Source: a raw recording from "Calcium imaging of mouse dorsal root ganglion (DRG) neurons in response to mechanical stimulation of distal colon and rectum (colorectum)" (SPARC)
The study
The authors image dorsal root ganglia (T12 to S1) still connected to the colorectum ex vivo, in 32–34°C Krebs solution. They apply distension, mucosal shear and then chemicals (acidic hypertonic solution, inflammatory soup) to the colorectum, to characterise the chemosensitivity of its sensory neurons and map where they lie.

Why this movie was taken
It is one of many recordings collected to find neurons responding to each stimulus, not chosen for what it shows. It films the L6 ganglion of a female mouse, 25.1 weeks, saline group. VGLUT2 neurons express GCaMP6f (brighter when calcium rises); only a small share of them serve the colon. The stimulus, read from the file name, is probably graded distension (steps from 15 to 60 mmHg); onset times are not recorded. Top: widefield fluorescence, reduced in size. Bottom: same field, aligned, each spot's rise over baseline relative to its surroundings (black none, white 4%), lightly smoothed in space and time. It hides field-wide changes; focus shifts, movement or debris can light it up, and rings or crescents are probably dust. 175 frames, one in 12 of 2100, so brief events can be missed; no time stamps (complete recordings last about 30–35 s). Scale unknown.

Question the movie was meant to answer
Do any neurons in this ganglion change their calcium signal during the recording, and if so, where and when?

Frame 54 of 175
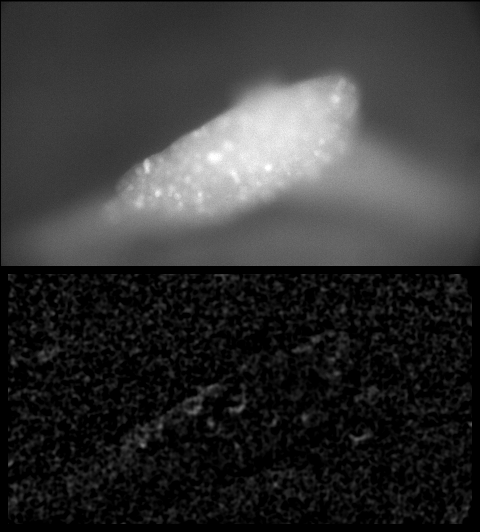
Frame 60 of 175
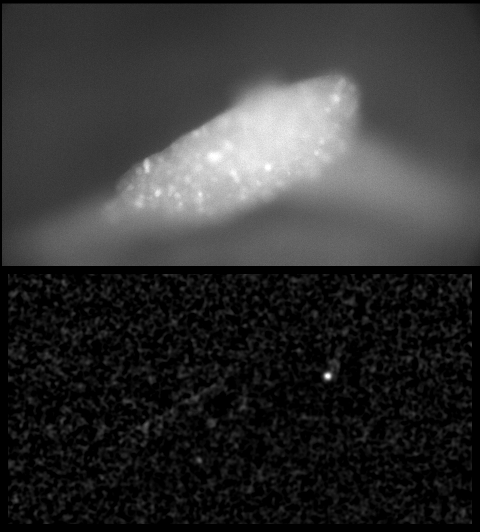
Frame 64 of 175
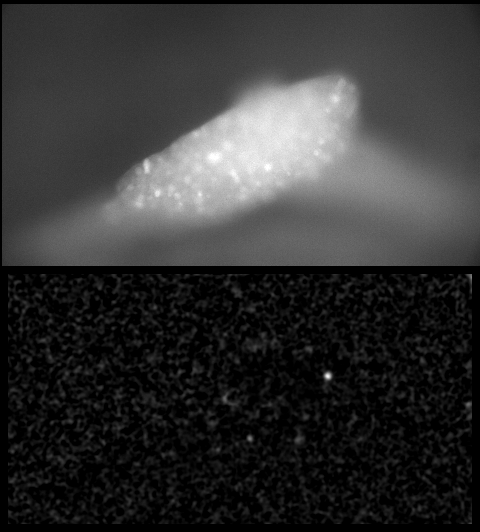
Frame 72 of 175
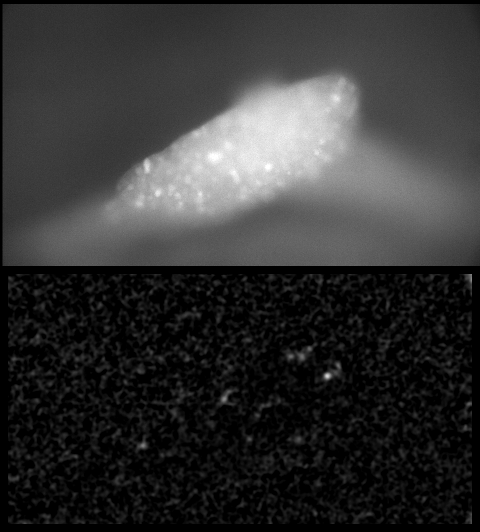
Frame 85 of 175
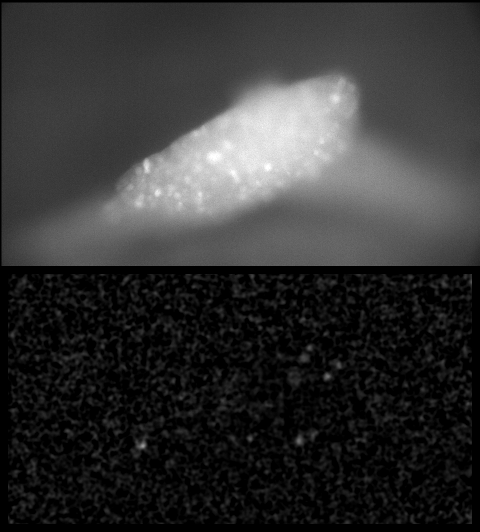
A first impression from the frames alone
The most active neuron climbs only in the gaps between probable distensions and falls only during them. Frames: the two visible climbs (about 53-58 and 85-88) both begin within a few sampled frames of the ganglion's return. The two main falls (about 81-85 and 130-146) both begin while it is held displaced. The gaps fill only about a quarter of each cycle, so two climbs in gaps would be somewhat unlikely by chance, though two events prove little. Inference: besides spontaneous bursting, the cell could be excited by release of stretch, or its ongoing discharge could be suppressed by distension. Against phase-locking, it stays high through the whole third step and through the third release, and no strong burst follows the fourth release.

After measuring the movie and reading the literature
A sensory neuron's bursts only loosely follow distension
One mouse sensory neuron brightened after two of four probable gut stretches ended, but it also brightened during a stretch and dimmed when there was no stretch, so ordinary spontaneous firing explains it at least as well as a link to the release of stretch.

The question is whether a sensory neuron can signal the end of a gut stretch, or be silenced by stretch, instead of being excited by it.

Two limits come first. The test that would decide this, the same cell recorded without distension or in repeats at the same focus, could not be run; and the counts go against the claim. In this one cell 2 of 4 sharp climbs lie in gaps, and rises follow 2 of 4 returns.

The cell is real: a compact soma changing by about 8%, unlike any of 694 control points. The border left by alignment marks four displacements of about 24 sampled frames, compatible with the published 5-s steps at about 0.20-0.24 s per sampled frame (inference). The large climb steepens within about one sampled frame of the first return, after a slow creep that began inside the step. A second climb follows the second return, and falls lie in steps 2 and 4. But a comparable climb occurs inside step 2, another follows the last return by about ten frames, and a large fall precedes all displacement. Step 3 and return 3 leave the plateau unchanged.

Net rise in gaps is nominally above chance (P 0.012-0.025, post hoc) but becomes -0.23% without the first climb. Onset falls give P 0.19 with random onsets and 0.051 with rigid shifts. Brightness correlates positively with displacement, about 0.6, which argues against suppression.

In three sibling recordings the cell is not visible. Seven other active spots there put 4 of 16 climbs in gaps, near the gaps' share of time. In another mouse, 1 S1 cell falls at 4 of 4 step onsets, beyond all 627 control points, but rigid-shift P is 0.05-0.10, two earlier statistics failed, and it shows no consistent rise at release. It is a lead for suppression only.

Processing is unlikely to create the trace. The top panel is not smoothed in time, and the climbs appear in it. Sampling one frame in 12 limits timing to about one sampled frame and hides brief events. The reference ring overlaps an active neighbour, which may exaggerate the in-step climb, although the raw soma and bottom panel show it too.

Irregular ongoing discharge, documented in gut afferents, is the best account at about 75%. Suppression is possible at about 12%; its nearest relative in print is the occasional bladder afferent inhibited by noxious stimuli. Release excitation is about 6%. Only fluorescence and its timing were seen; distension, firing, colonic origin and cause were not tested.

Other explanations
1) Ongoing discharge suppressed by distension, recovering in gaps: about 12%. For: falls in steps 2 and 4; onset drops in 3 of 4 steps (rigid-shift P 0.051); in another mouse 1 S1 cell drops at 4 of 4 onsets (+4.5, +3.4, +1.0, +3.1%; 0 of 627 control points match; random-onset P 0.002 mean, 0.011 minimum). Against: in the target, brightness correlates positively with displacement (r about 0.6), it stays high throughout step 3, climbs in step 2, and random-onset P is 0.19. In S1, rigid-shift P is only 0.05-0.10, the cell was chosen after seeing it, and it bursts inside steps.
2) Excitation by release: about 6%. For: 2 of 4 returns (+5.3, +2.2%). Against: returns 3 and 4 (-0.9, +0.4%), where displacement is of similar size or larger.
3) Traction on ganglion or nerve, or colon contraction after release: about 4%. Neither was measured; returns 3 and 4 count against both.
4) Motion, focus or processing artefact: about 3%. Residual shift at most 0.12-0.24 px; control points lack the pattern; the trace does not step with displacement. Axial focus was not measured separately.

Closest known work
Nearest: PMC13254814 (passages opened): mouse bladder afferents recorded at L6/S1 roots; an occasional fourth class fires constitutively and is inhibited by noxious stimuli, not studied further. Same: ongoing activity lowered by strong distension in a pelvic organ. Differs: bladder, electrical recording, no climb at release in the passages read. What would be left as new is the same class in the colorectum; these data do not establish it.
PMC5298880 (passages opened): spontaneous irregular firing in 24 of 28 human rectal nerves, with quiet periods up to 30 s. Same: irregular ongoing activity. Differs: human, multiunit, no distension steps.
PMC4983623 (passages opened): spontaneous discharge of mouse gastrointestinal afferents; nerve recordings.
PMC7991386 (opened): same method and stimulus; no suppressed or release class.
PMC6513768 (passages opened): 791 mouse colorectal afferents by optical recording; the same four classes; a search for 'spontaneous', 'ongoing', 'inhibit', 'release' returned no match.
PMC6288476 (review, passages opened): stretch- and contraction-activated classes; no release class seen.
PMC3791392 (passages opened): stretch switches on discharge in mouse rectal endings, the opposite sign.
PMC12140901 (passages opened): after nerve injury, ganglion neurons respond to movement of vessels within the ganglion; a lead for the traction rival only.

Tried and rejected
Not runnable: all 2100 raw frames, valve times, repeats at the same focus, a recording of this cell without distension, a ring excluding the neighbour (no tool calls left).
Finding the cell in sibling layers: not visible there.
Motion as the cause: not favoured by control points or residual shifts.
The S1 cell as a release response: a fixed-disc trace looked convincing, but the soma moves up to 3 px and that statistic lay within the control range. After local alignment my first end-of-step statistic also failed (falls 2.1, 0.7, 0.0, 3.1; rises 0.3, 0.3, 0.9, 0.5). The onset-drop statistic was defined after those failures.
S1 spots that step with displacement near edges or rings were not taken as cells.
Searches for off-responses found no colorectal case, but they cover open papers only.

